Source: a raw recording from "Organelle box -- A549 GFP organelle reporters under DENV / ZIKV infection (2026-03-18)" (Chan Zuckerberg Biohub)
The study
Live A549 human lung adenocarcinoma cells, each well carrying one GFP-tagged organelle marker, were imaged every 6 hours on a spinning-disk confocal in two uninfected wells, a Dengue-virus well and a Zika-virus well. With this marker there are 17 uninfected, 9 Dengue and 9 Zika fields.

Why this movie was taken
It is one uninfected control field (well A4) from this systematic collection, for comparison with infected wells; it was not chosen for any event. Left panel: GFP-tagged ATG101, a marker for autophagosome formation sites, as a maximum projection that may not span the cells' whole depth; gamma 0.7, fixed contrast, brightest parts can saturate. Right panel: label-free phase of the same field, one plane, reconstructed from brightfield. No channel marks nuclei, membranes or infection. Scale 0.353 µm per pixel. Only 4 frames, at 0, 6, 12 and 18 h after the first frame, so cells can move, divide or detach unseen between frames. Bleaching, drift and focus are not corrected. Fields of one well may overlap and are not independent replicates.

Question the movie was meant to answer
Without virus, how are the ATG101 signal and the cells' number, shape and arrangement distributed, and do they change over 18 h?

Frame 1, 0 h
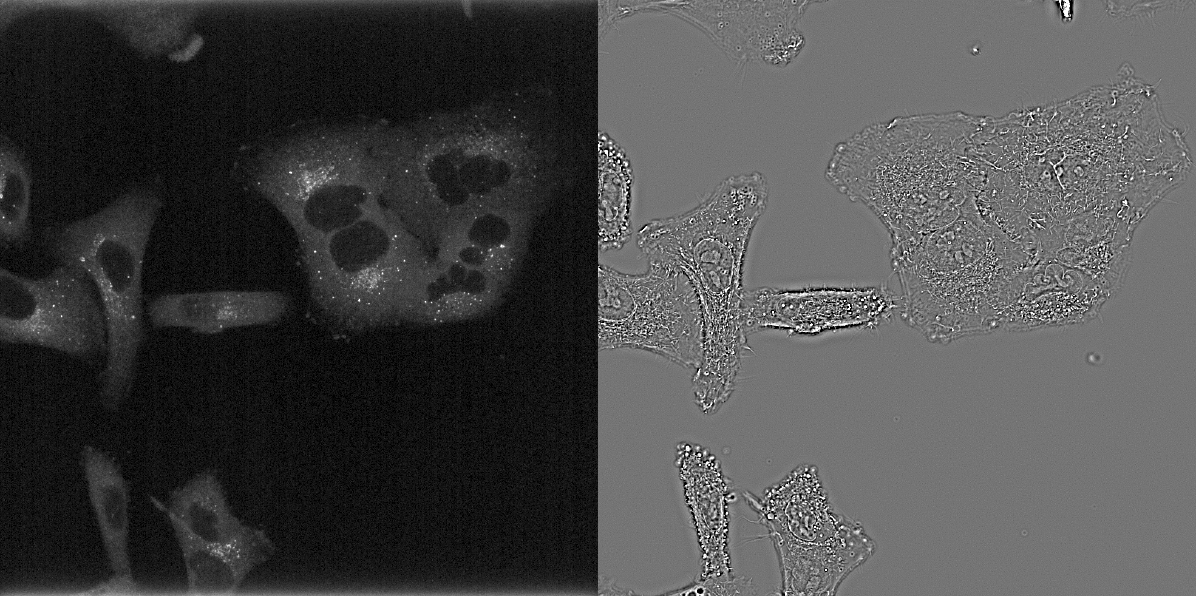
These A549 lung carcinoma cells carry GFP-ATG101, a subunit of the ULK1 complex (with ULK1, ATG13 and FIP200) that starts autophagy. In other work, active mTORC1 in fed cells restrains this complex and leaves most of it dispersed in the cytosol. When autophagy is induced, it gathers at ER-associated sites where phagophores form, and the puncta usually last only minutes. Dengue and Zika viruses remodel the ER and engage autophagy, so this uninfected field sets the baseline for ATG101 and for cell number and shape.

The cells now look consistent with low, basal autophagy: ATG101 is mostly diffuse in the cytoplasm and largely excluded from the nuclei, with scattered puncta and denser granular clusters beside many nuclei. Those clusters may be initiation sites crowded near the cell centre, but without a second marker, lysosomal autofluorescence or GFP aggregates remain possible.

The culture is sparse. Spread and spindle-shaped cells border open substrate, and a narrow cell with strong phase edges, probably thicker, bridges toward a broad, flat island. Some island cells have clustered, lobed GFP-free areas, probably multilobed or fragmented nuclei left by faulty mitosis, although vacuoles cannot be excluded. Such abnormalities therefore exist here without added virus.

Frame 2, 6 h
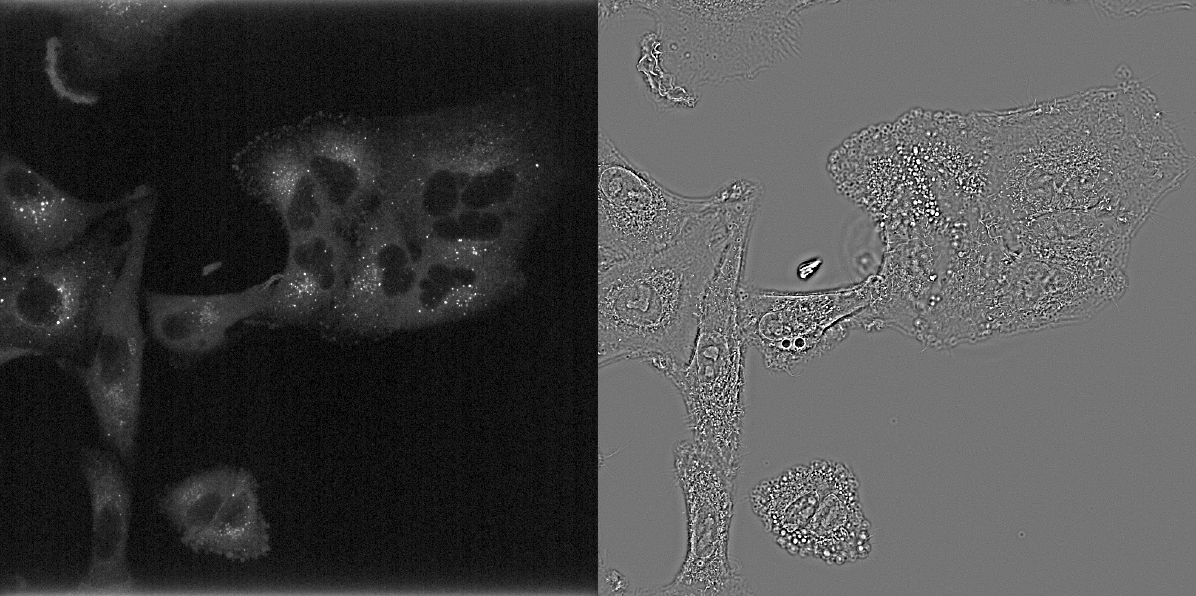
The culture has rearranged by migration and spreading, and the island has probably gained cells by division, while ATG101 stays mainly cytosolic. The cell at the left edge has spread inward beside its neighbours, and the spindle cell's nucleus has moved about 30 µm, so the cell nearly meets the one below. The bridging cell has flattened, exposing its nucleus, and sends a tapered process to the island; it was probably respreading or crawling. Below, two touching cells have drawn together into one compact, beaded body in which a boundary runs between their nuclei. Retraction or mild stress could explain this, and they remain attached.

In the island's left half, two large GFP-free nuclear areas (about 270 µm² each) have become four smaller ones (about 165-220 µm²), and blebs now cover the upper pair's surface and margin. Two unseen divisions followed by respreading are the likeliest cause: another uninfected well of this set also shows beaded, newborn-looking cells. Hidden overlapping nuclei remain possible. Several nuclei are still lobed, which modestly favours abnormal nuclei over short-lived vacuoles.

ATG101 puncta are brighter and coarser beside the nucleus of the upper left-edge cell, but fainter in the spindle and bridging cells. Initiation probably varies between cells, though focus, lysosomal autofluorescence or aggregates could contribute; puncta alone do not measure autophagic flux.

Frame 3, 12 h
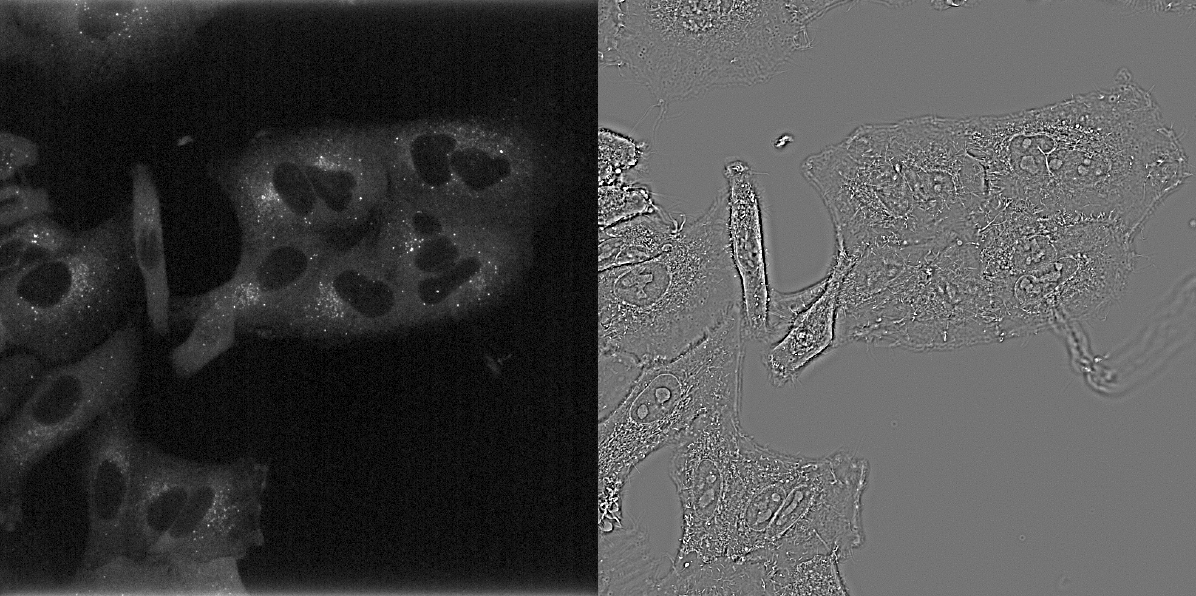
The culture keeps migrating and spreading, and ATG101 still shows a basal pattern, mostly cytosolic with clusters beside nuclei. The left-edge cell with the large oval nucleus keeps about as many puncta as at 6 h, roughly 60, the brightest slightly dimmer, while a neighbour squeezed against the edge carries the coarsest ones. Initiation sites are therefore not steadily accumulating, though focus or bleaching could contribute.

The compact, beaded lower pair has respread with a smoother margin beside its neighbour, so its retraction was reversible rather than early death. Its two nuclei lie pressed together with a line between them, each with its own puncta. The island's beaded left edge has smoothed too.

Where the spindle and bridging cells lay, there are now two narrow, probably thicker cells and a broader elongated one. Two more compact, thick cells sit together at the left edge. Unseen divisions, or migration and reshaping, could explain both; identities cannot be traced over six hours.

The island's left half still holds four separate nuclei, and the lower two are regular ovals, so the doubling seen at 6 h has lasted and supports division over nuclear reshaping. In the right half the upper lobed mass is now a clear pair of about the same total area (roughly 400 against 370 µm² at 0 h), so it probably held two nuclei from the start. Phase shows nucleolus-like bodies inside several GFP-free areas, favouring nuclei over vacuoles.

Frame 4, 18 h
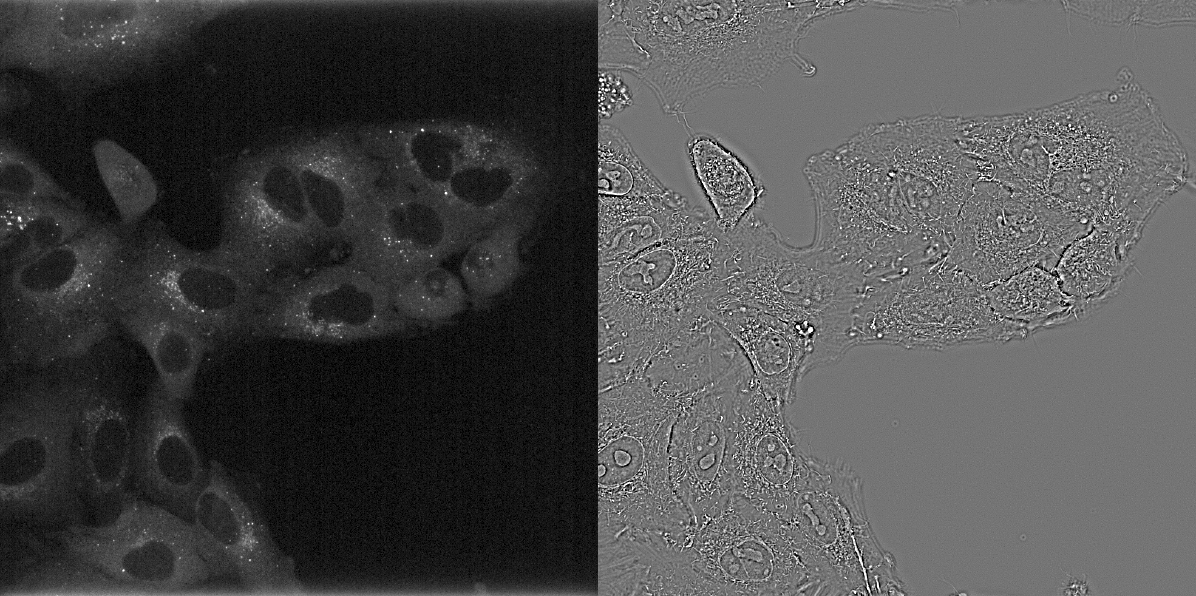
The uninfected culture closes its gap and probably gains cells, while ATG101 keeps its basal pattern. An island cell has probably crawled toward the left-hand cells, about 27 µm in six hours, because a similar nucleus with puncta on its left now lies in the gap. Below it, one of the two narrow, thick cells appears to have flattened, exposing its nucleus. The other has probably shortened into a thick ovoid with diffuse ATG101 and a small central group of puncta. Its angular outline suggests retraction more than mitotic rounding, though early mitotic entry is not excluded.

At the island's lower right, two small, tightly apposed cells with faint, small nuclear areas resemble new daughters from an unseen division. They stand where the cell with an elongated, lobed nucleus lay at 12 h, so that nucleus probably did not prevent mitosis. Its upper neighbour remains, with one lobed nucleus and its own puncta, so the earlier cluster probably combined nuclei of separate cells. The pressed pair of nuclei at the lower left is gone; mononucleate cells spread there instead, through separation of that pair, division or immigration.

Perinuclear ATG101 clusters persist, and one left-edge cell carries coarse, bright puncta. Across the field, puncta hold about 4% of the cells' ATG101 signal, no more than the roughly 5% at 0 h. This heterogeneity, without a field-wide rise, argues against culture-wide autophagy induction over 18 h, though flux remains unmeasured.

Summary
GFP-ATG101 reports one subunit of the ULK1 complex, which other work shows is restrained by mTORC1 in fed cells and moves to initiation sites when autophagy starts (PMC5869855). These uninfected A549 cells kept a basal-like pattern at 0, 6, 12 and 18 h: diffuse cytoplasmic ATG101, largely GFP-free nuclei, and puncta often clustered beside nuclei. Puncta held about 5% of the cells' signal at 0 and 6 h and about 4% at 12 and 18 h. Coarse, bright puncta recurred in cells at the left edge, without a steady rise across the field.

Meanwhile the culture rearranged. By 6 h two large nuclei in the island's left half had become four smaller ones, which persisted, so two divisions are likely; the lower pair was compact and beaded, and the bridging cell had flattened and met the island. By 12 h the lower region had smoother, spread margins, consistent with recovery. By 18 h cells joined the left group to the island and filled the lower left, and two small apposed cells at the island's edge suggested another recent division. Migration, spreading and probably proliferation explain this; no division was captured in progress.

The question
The movie answers this partly. ATG101 is mainly cytosolic with perinuclear puncta that vary between cells, and all four frames show this distribution without a sustained field-wide increase. Visible nuclear areas rise from roughly a dozen at 0 h to about twenty at 18 h, and cells cover about 40% of the field at first and nearly 60% at the end. Lobed nuclei, edge cells and immigration make the count approximate and separate from a true division rate. Shape and arrangement clearly change: separated spread, spindle and narrow cells at 0 h become a more connected culture at 18 h, though open substrate remains. Six-hour gaps, uncorrected bleaching and focus, and a single field prevent conclusions about puncta dynamics, flux or the whole well.

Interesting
1. Nuclear abnormality: several island cells have paired or lobed GFP-free areas, some with nucleolus-like bodies, and a cell with such a nucleus probably divided between 12 and 18 h. Failed cytokinesis or faulty chromosome segregation could produce them; in another uninfected well of this set, three beaded newborn-looking cells replace one large cell, as a multipolar division would. I am moderately confident they are nuclear, but not of cell boundaries. DNA and membrane dyes with 10-minute imaging would test this.

2. What the coarse puncta are: ATG13, ATG101's partner, stays at an initiation site only about 3 minutes, and initiation is repressed in mitosis (PMC7138195). Yet coarse puncta recur at the left edge, and a round cell with a metaphase-like plate in another uninfected well also carries bright ones. Some coarse puncta may therefore be aggregates or lysosomal signal rather than active sites. Confidence is low; ATG13 or WIPI2 co-labelling, a lysosome dye, untagged cells and imaging every 20 seconds would test this.

3. Reversible beading: at 6 h the lower pair and the island's left part are beaded, and both are smoother at 12 h. In the island, beading accompanies the doubled nuclei, so respreading after division may explain it. The lower pair already had two nuclei at 0 h, and a left-edge cell and a narrow cell were beaded then, so retraction and respreading without division probably bead cells too. Smooth neighbours at 6 h argue against a stress shared by the whole culture. Frequent imaging with membrane, actin and histone markers would test this.

